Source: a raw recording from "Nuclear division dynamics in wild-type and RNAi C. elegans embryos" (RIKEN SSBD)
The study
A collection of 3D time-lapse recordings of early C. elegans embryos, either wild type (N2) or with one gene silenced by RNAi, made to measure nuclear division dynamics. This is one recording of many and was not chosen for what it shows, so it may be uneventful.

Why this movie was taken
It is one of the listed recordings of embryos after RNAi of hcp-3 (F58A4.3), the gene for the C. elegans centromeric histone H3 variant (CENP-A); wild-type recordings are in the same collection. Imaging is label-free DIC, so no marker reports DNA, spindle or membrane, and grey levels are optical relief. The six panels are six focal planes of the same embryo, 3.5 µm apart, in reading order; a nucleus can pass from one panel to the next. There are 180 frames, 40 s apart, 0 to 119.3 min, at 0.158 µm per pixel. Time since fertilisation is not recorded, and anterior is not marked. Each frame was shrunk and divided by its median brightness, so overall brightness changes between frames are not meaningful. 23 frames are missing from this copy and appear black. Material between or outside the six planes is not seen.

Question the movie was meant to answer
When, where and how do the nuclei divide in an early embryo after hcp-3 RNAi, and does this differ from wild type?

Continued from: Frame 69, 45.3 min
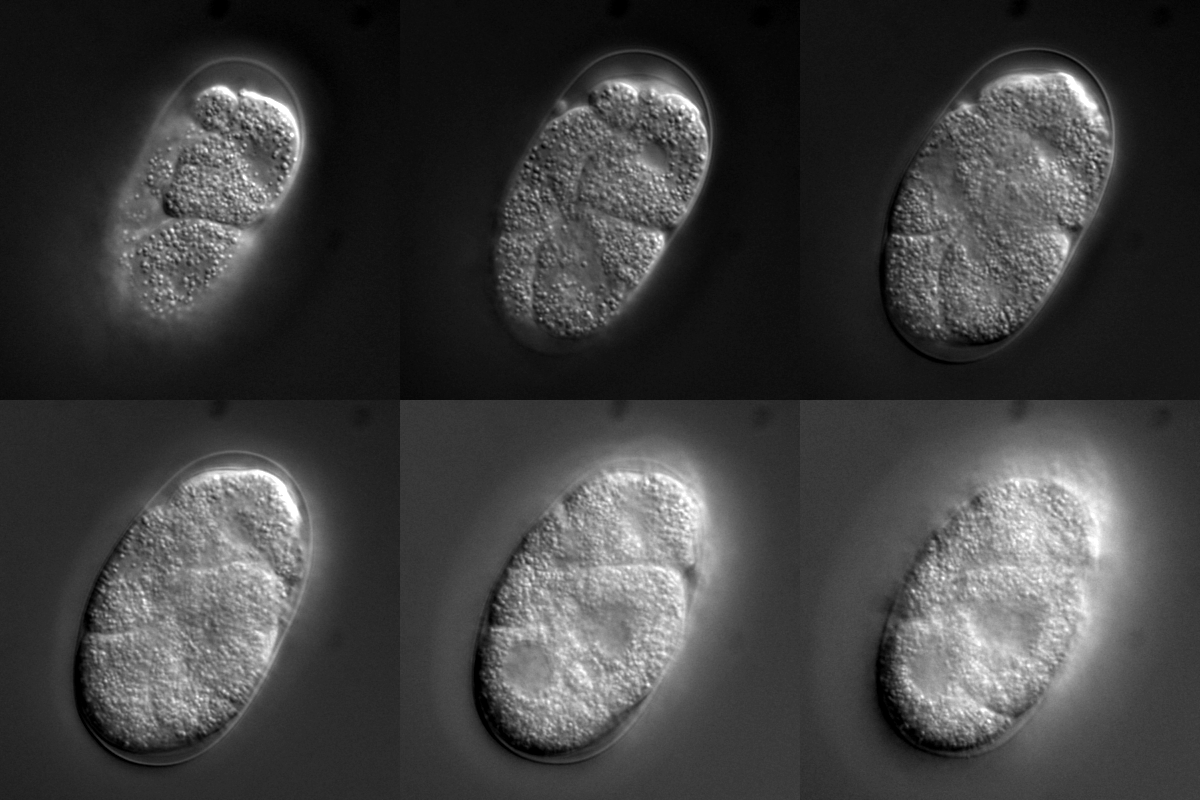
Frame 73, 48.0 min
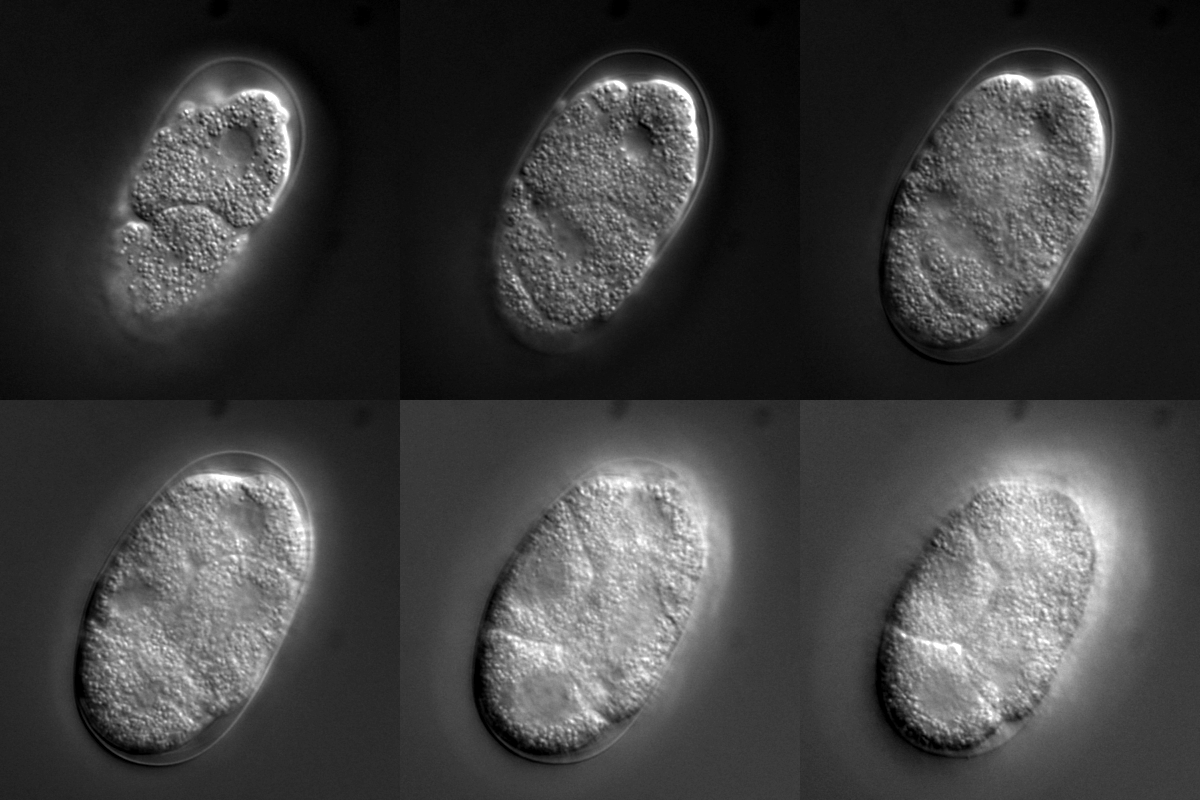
EMS now enters mitosis about 6–8 min after ABp and ABa, while P2 stays behind, so the lineage order still holds, although EMS follows the AB cells by only about 4 min in two wild-type recordings. EMS's broad nuclear area is clear in the two deepest planes at 46.0 min, blurs by 47.3 min, and by 48.0 min leaves only an ill-defined, granule-poor zone, fitting nuclear envelope breakdown. P2 keeps its rounded nucleus.

The AB daughters are rebuilding nuclei. The small disc in ABa's upper daughter grows into a distinct round nucleus in the first two planes, and a second disc lies beneath it in the fourth plane by 46.0–47.3 min, so both ABa daughters now have nuclei. On the posterior flank a disc forms in the third plane over the same minutes, and by 48.0 min another lies in the fifth plane, anterior to P2 and beside a new cell boundary. These probably belong to ABp's two daughters. Nuclei stacked in this way support completed AB division through the depth of the stack.

The anterior cortex calms, its large lobe giving way to smaller blebs. ABa's straight border with EMS shifts forward and fades, probably as the AB daughters and EMS rearrange.

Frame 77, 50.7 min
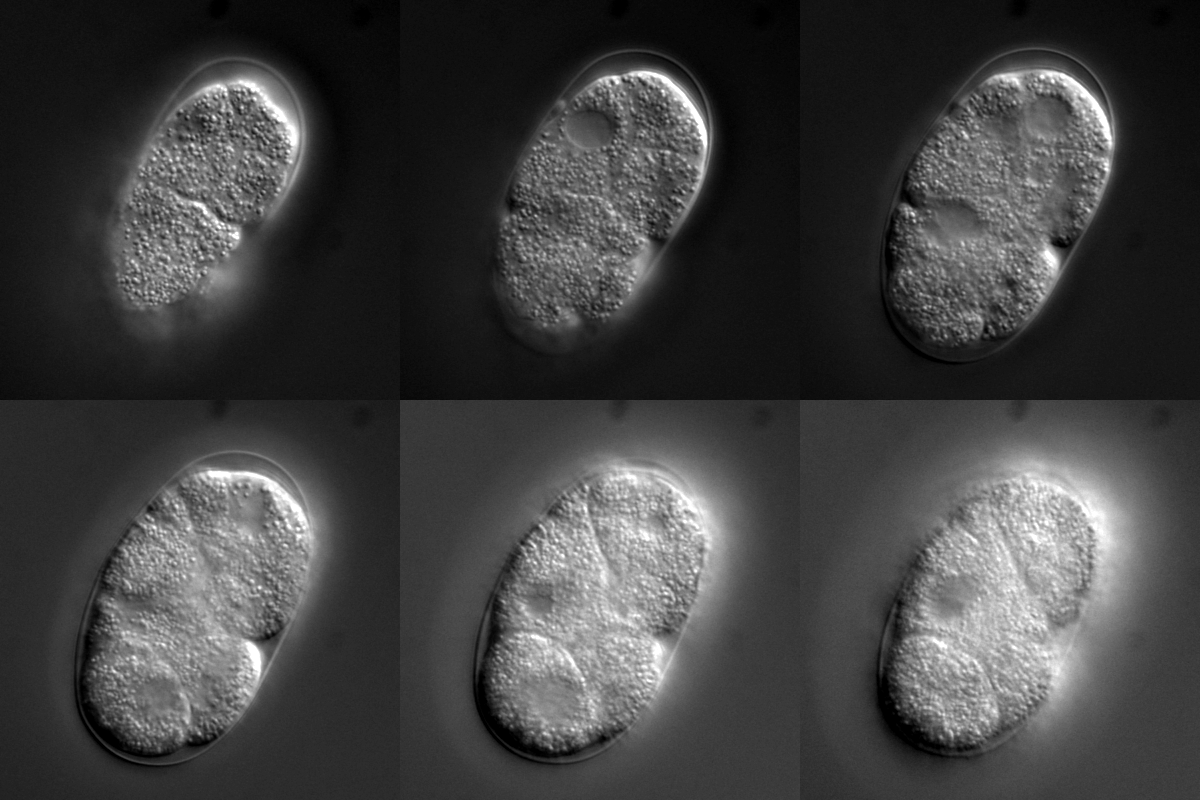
EMS probably begins cytokinesis, while the AB daughters settle into interphase. A cleft opens by 49.3 min on the flank opposite the fifth-plane disc. By 50.7 min it is deep in planes three to five, with a rounded cell behind it beside P2. Its timing, soon after EMS's envelope breakdown, and its position fit a furrow separating anterior MS from posterior E. A cleft between EMS and an AB daughter is the alternative, as the furrow is not traced right across.

The uppermost anterior nucleus shifts across the embryo and deeper, ending in the second plane, while another sits in the third across a faint partition. These are probably ABa's two daughters, rearranging as anterior blebbing subsides. Along the other flank, a broad, perhaps lobed body in the third plane and a smaller, compact one in the fifth and sixth may be ABp-derived nuclei of unequal size, as missegregation predicts, though focus affects apparent size.

P2 rounds up sharply, probably by cortical stiffening before mitosis. Its nucleus remains but its edge softens, so breakdown may be near.

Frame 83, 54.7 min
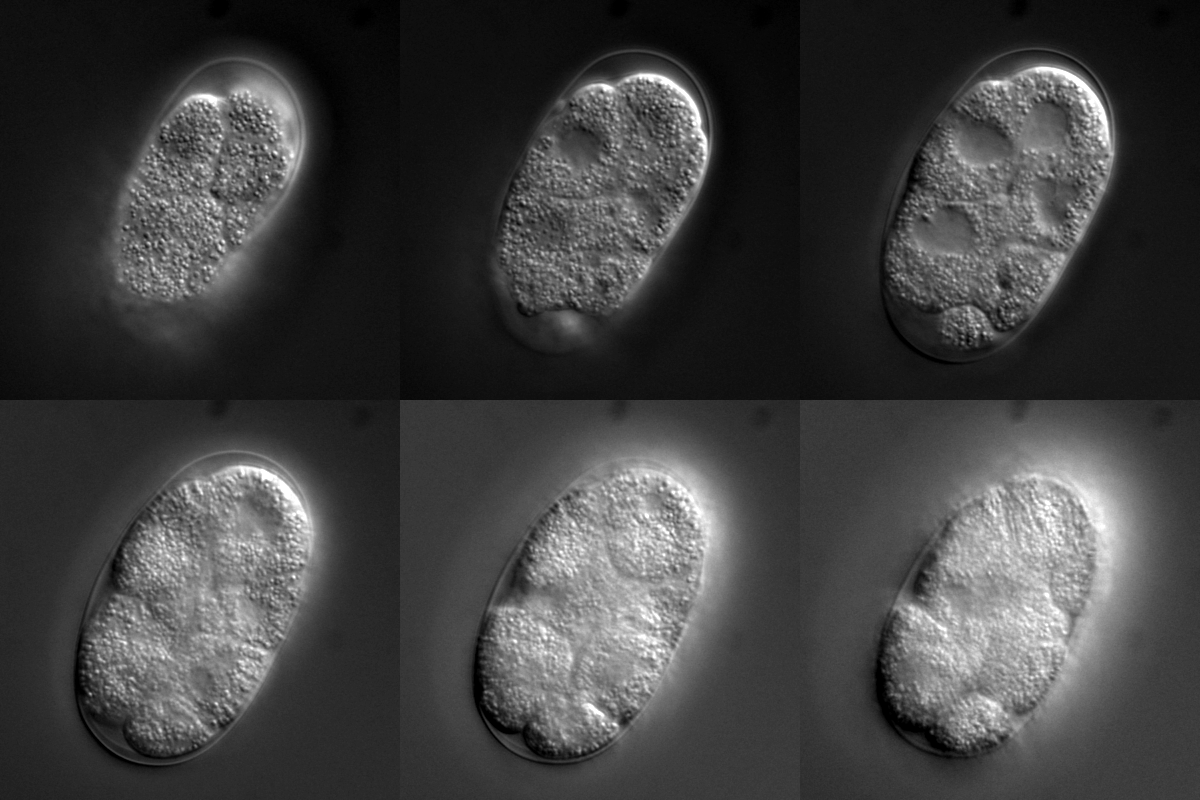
P2 completes an unequal division, still last in the lineage order. Its nucleus becomes a vague, granule-poor area by 51.3–52.0 min, fitting envelope breakdown about 4 min after EMS. P2 then loses its round outline and stretches toward the posterior tip at 52.7 min. A furrow indents it by 53.3 min, and by 54.7 min a small, granular cell, probably P3, sits at the tip beside the larger presumed C. Posterior polarity and spindle positioning therefore still work despite the abnormal chromatin.

The AB daughters stay in interphase and their nuclei swell. Four large smooth bodies share the third plane by 54.7 min, but only three are theirs. The fourth, on the flank just ahead of the EMS cleft, takes shape as adjoining lobes only between 50.7 and 52.7 min, about 5 min after EMS's envelope breakdown and well after the AB nuclei re-formed. A smooth area appears at the same time in the cell behind the cleft. These are therefore probably MS and E rebuilding nuclei after completed cytokinesis, and MS, like EMS before it, has a lobed one.

A cleft now separates the two anterior AB cells. The deeper flank AB nucleus spreads into an ill-defined band by 54.7 min, perhaps prophase, perhaps movement out of focus.

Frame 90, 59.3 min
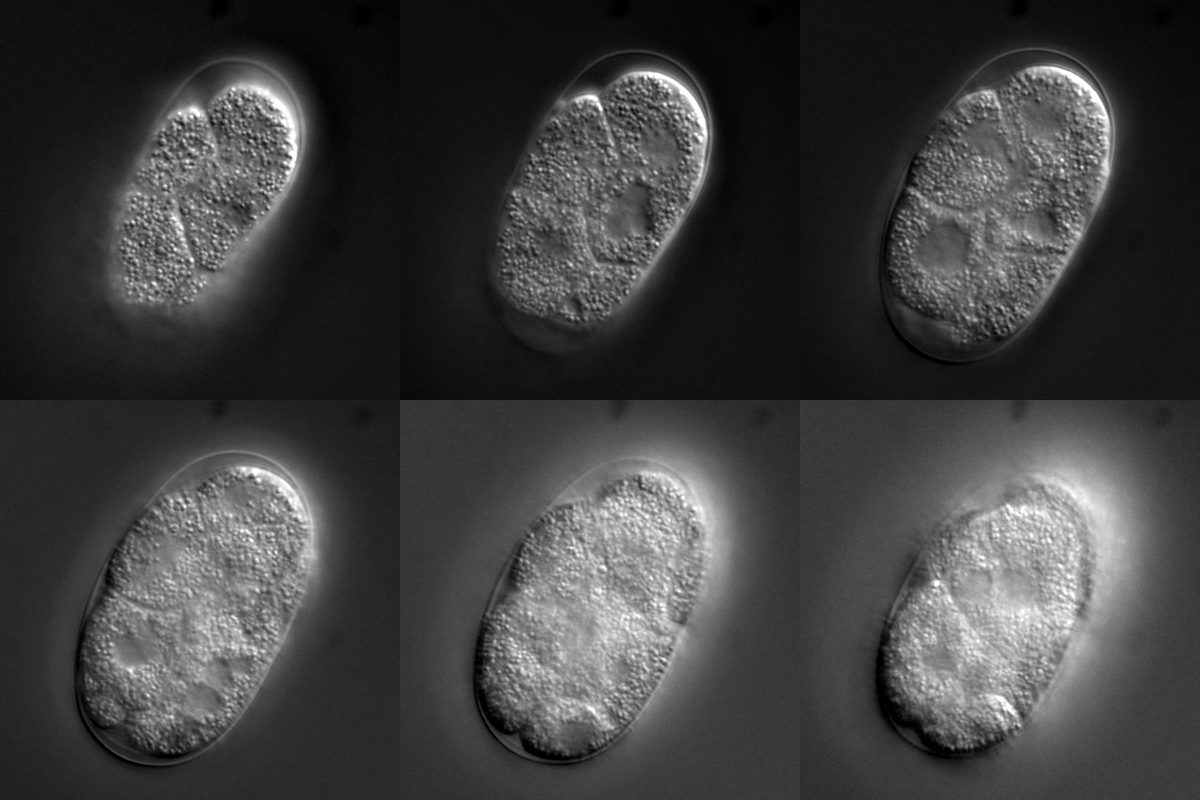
The anterior AB daughters begin their next mitosis while the two ABp-derived nuclei, MS and E remain in interphase or prophase. One anterior nucleus is sharply outlined in the third plane until 58.0 min, blurs by 58.7 min and leaves a vague granule-poor area by 59.3 min, fitting envelope breakdown. That is about 20 min after ABa's, so the cell-cycle clock still runs despite the presumed missegregation. Its neighbour's nucleus is softening too. The ABa side thus appears to lead again.

The presumed MS pushes toward the uppermost planes, extending a long, straight interface with its AB neighbour, while its nucleus of two or three partitioned lobes becomes prominent in the second plane. This looks like cell rearrangement rather than cytokinesis. MS normally divides after this AB round, so its nucleus is expected to persist here.

P3 leaves the third plane as its larger neighbours cover it, but persists deeper at the posterior tip, where a smooth patch is probably its nucleus. The smooth bodies beside it lie in the presumed E, and C's re-forming nucleus is a separate patch on the other flank in the deepest plane. A paired smooth area further forward in that plane probably belongs to the deep ABp daughter, as a lobed nucleus or two bodies.

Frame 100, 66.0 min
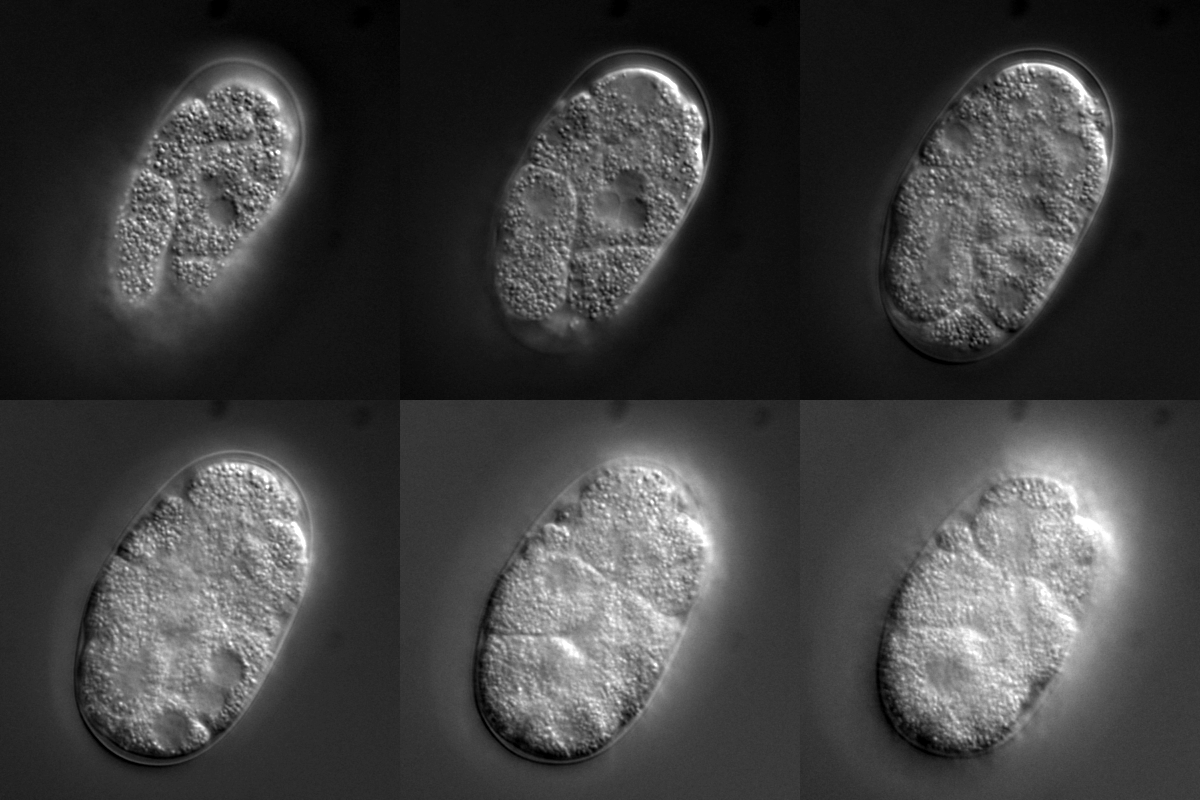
The AB daughters pass through mitosis over several minutes, led by the anterior pair. These cells, already losing envelopes at 59.3 min, probably divide: clefts cut between the anterior cells by 62–64 min, the cortex turns lobed, and by 66.0 min small blebs line the flank and a smooth patch there may be a re-forming nucleus. In the deepest plane the paired smooth area disappears around 60 min as its cell rounds up around a clear centre, and new boundaries cross that region by 64–66 min, so the deep ABp daughter probably divides too. The posterior ABp daughter is last. Its sharp third-plane nucleus survives at 62.0 min and is gone by 64.0 min, about 3–4 min after the anterior pair's. It rounds up, then elongates, leaving a streak of granule-poor cytoplasm probably marking its spindle.

The presumed MS keeps its nucleus throughout, partitioned into lobes. Because MS normally follows this AB round, that persistence alone does not show a delay.

P3 and its neighbour, probably E, now have distinct nuclei in the fourth plane, and C has one in the deepest planes on the opposite flank, so the EMS and P2 daughters are all in interphase.

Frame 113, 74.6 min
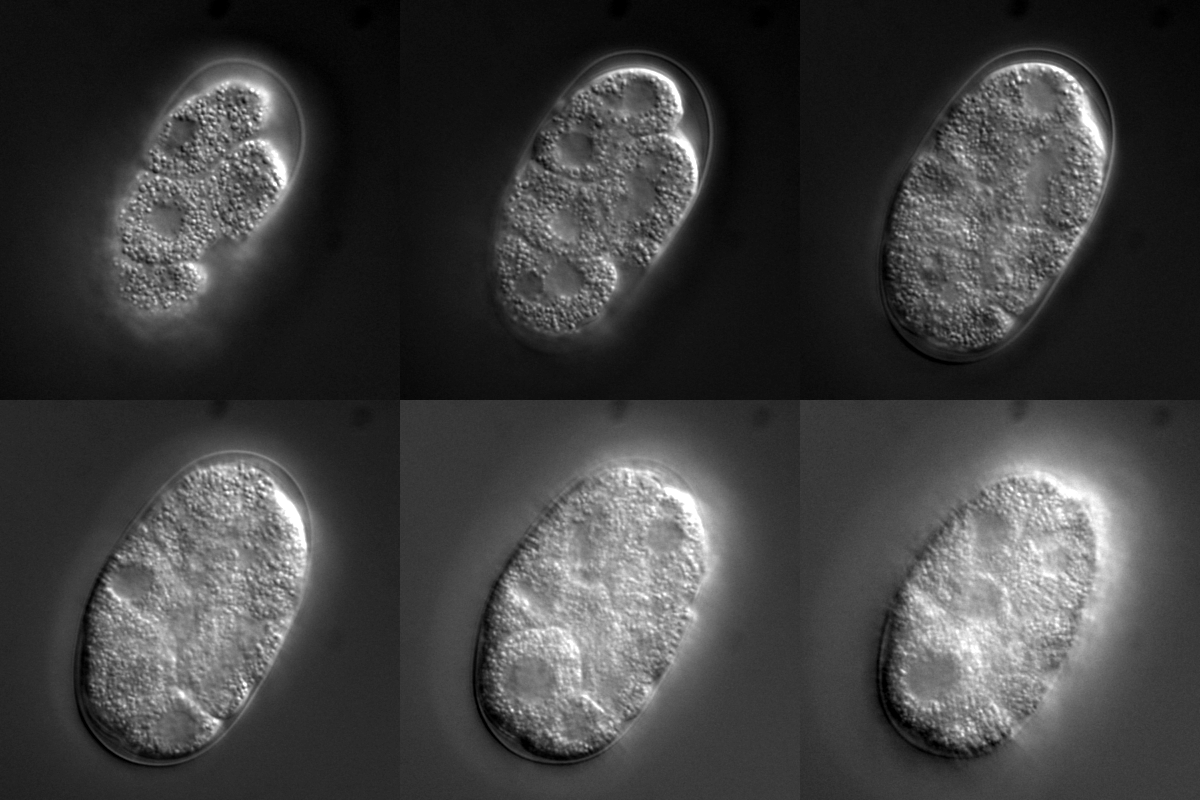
The posterior AB cell that was elongating at 66.0 min completes cytokinesis, and its daughters rebuild unequal nuclei. A boundary crosses it in the second plane by 68.0 min. By 74.6 min the anterior daughter has one nucleus, while the posterior one holds a large and a small body side by side. This again fits missegregated chromatin enclosed separately. The anterior AB daughters also regain round nuclei, now well formed in the second plane.

The presumed MS enters mitosis. The two clear compartments of its nucleus at 68.6 min give way to one broad profile by 70.6 min, perhaps pressed together, as the cell rounds up. The nuclear edge blurs by 72.7–73.3 min, leaving a vague elongated area, about 26 min after EMS broke down its own envelope. The presumed E, beside P3, loses its nucleus at almost the same time: it is outlined at 72.0 min and faded by 73.3 min. These sisters normally divide close together, which supports the assignment.

C, the rounded deep cell on the opposite flank, still has a large nucleus at 74.6 min, and P3 keeps its nucleus too, so the P2 daughters follow the EMS daughters, as they normally do.

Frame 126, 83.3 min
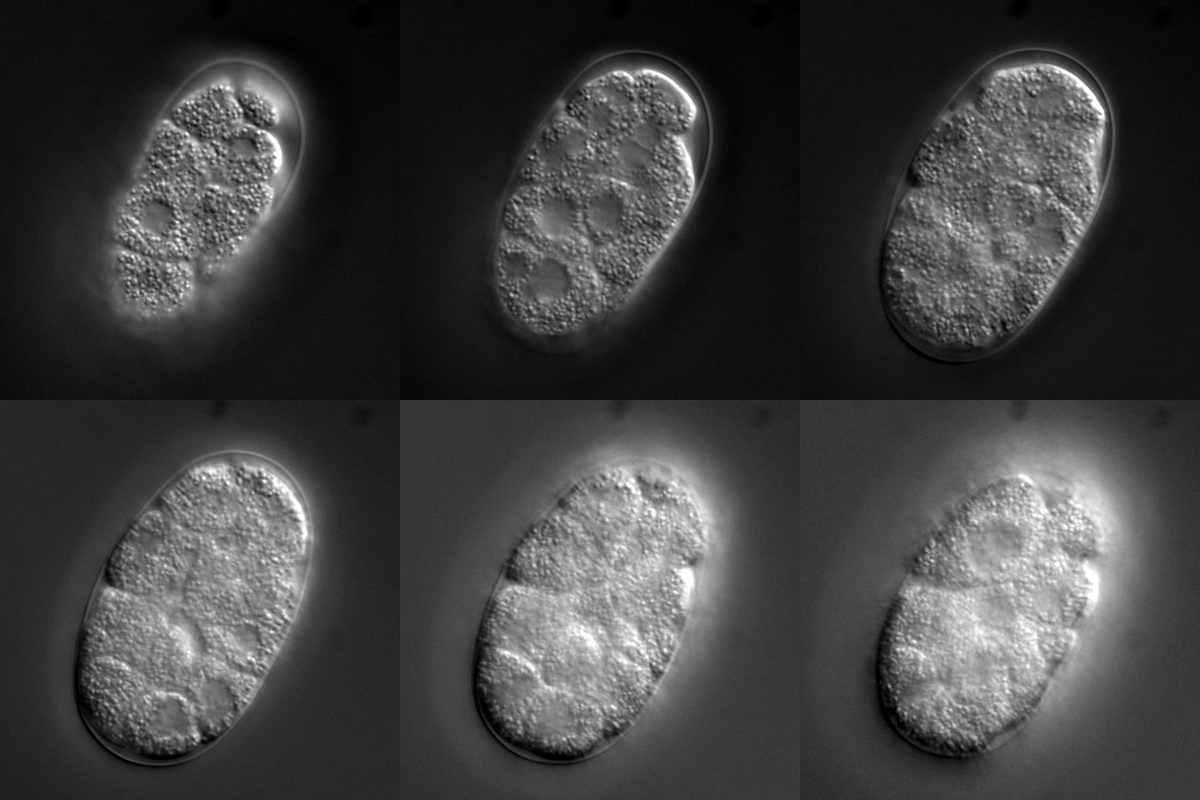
The embryo keeps dividing in its normal lineage order, but its AB cells fall out of step with one another. The presumed MS, whose nucleus disappeared around 73 min, lengthens, and by 78.6 min a cleft crosses it in the second plane. By 82.0 min a compact nucleus lies posterior to the cleft, probably in MSp, and a less defined smooth area anterior to it, probably in MSa. Mitosis took 4–5 min from envelope breakdown to furrowing. E also divides, as two nuclei replace its single one by 81–83 min. The nucleus now visible beside P3 is probably one of these.

C's large nucleus fades around 77.3 min, after those of MS and E. Curved boundaries later appear there, probably reflecting its division, although rearrangement is possible. P3 stays undivided.

The anterior AB cells have already begun another round: their nuclei blur or disappear between 77.3 and 82.0 min, and new clefts then subdivide the anterior cap. One deep anterior nucleus and two on the posterior side remain. The unequal bodies persist side by side in the hindmost of these cells, so it is still in interphase. AB cells normally divide in near synchrony, so this spread fits chromatin divided unequally among them.

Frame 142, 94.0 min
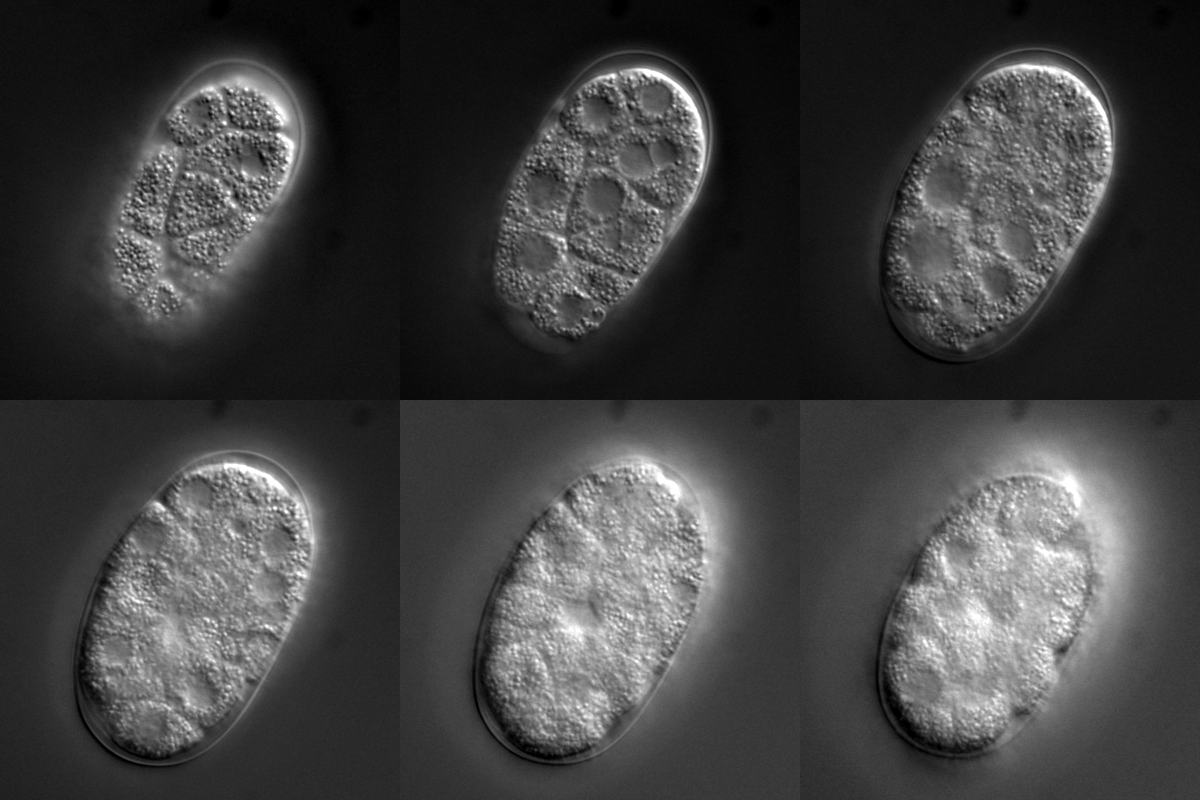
The anterior cells finish the round that split the cap and return to interphase. Round nuclei reappear there by 86.6 min and swell. Just behind them, the presumed MSa holds two smooth bodies divided by a thin partition in the second plane at 94.0 min. They lie where the ill-defined area formed anterior to the MS cleft at 82.0 min, so they are probably compartments of one cell, as expected when missegregated chromatin is enclosed separately. EMS, MS and now MSa have each had such a nucleus.

A deep anterior cell, probably AB-derived, follows late. Its large nucleus lasts to 89.3 min in the sixth plane and is gone by 91.3 min, fitting envelope breakdown about 10 min after its anterior relatives. Smooth patches nearby at 94.0 min may belong to neighbours, so its division is not established.

The posterior cell that held unequal nuclear bodies keeps its large nucleus, more than 20 min after its birth, suggesting a prolonged interphase. The smaller body is no longer distinct, through fusion or movement.

At the posterior tip, cells draw away from the eggshell, and a small nucleated cell emerges in the second plane. It could be a P3 daughter or a rearranged neighbour; no furrow is traced to decide.

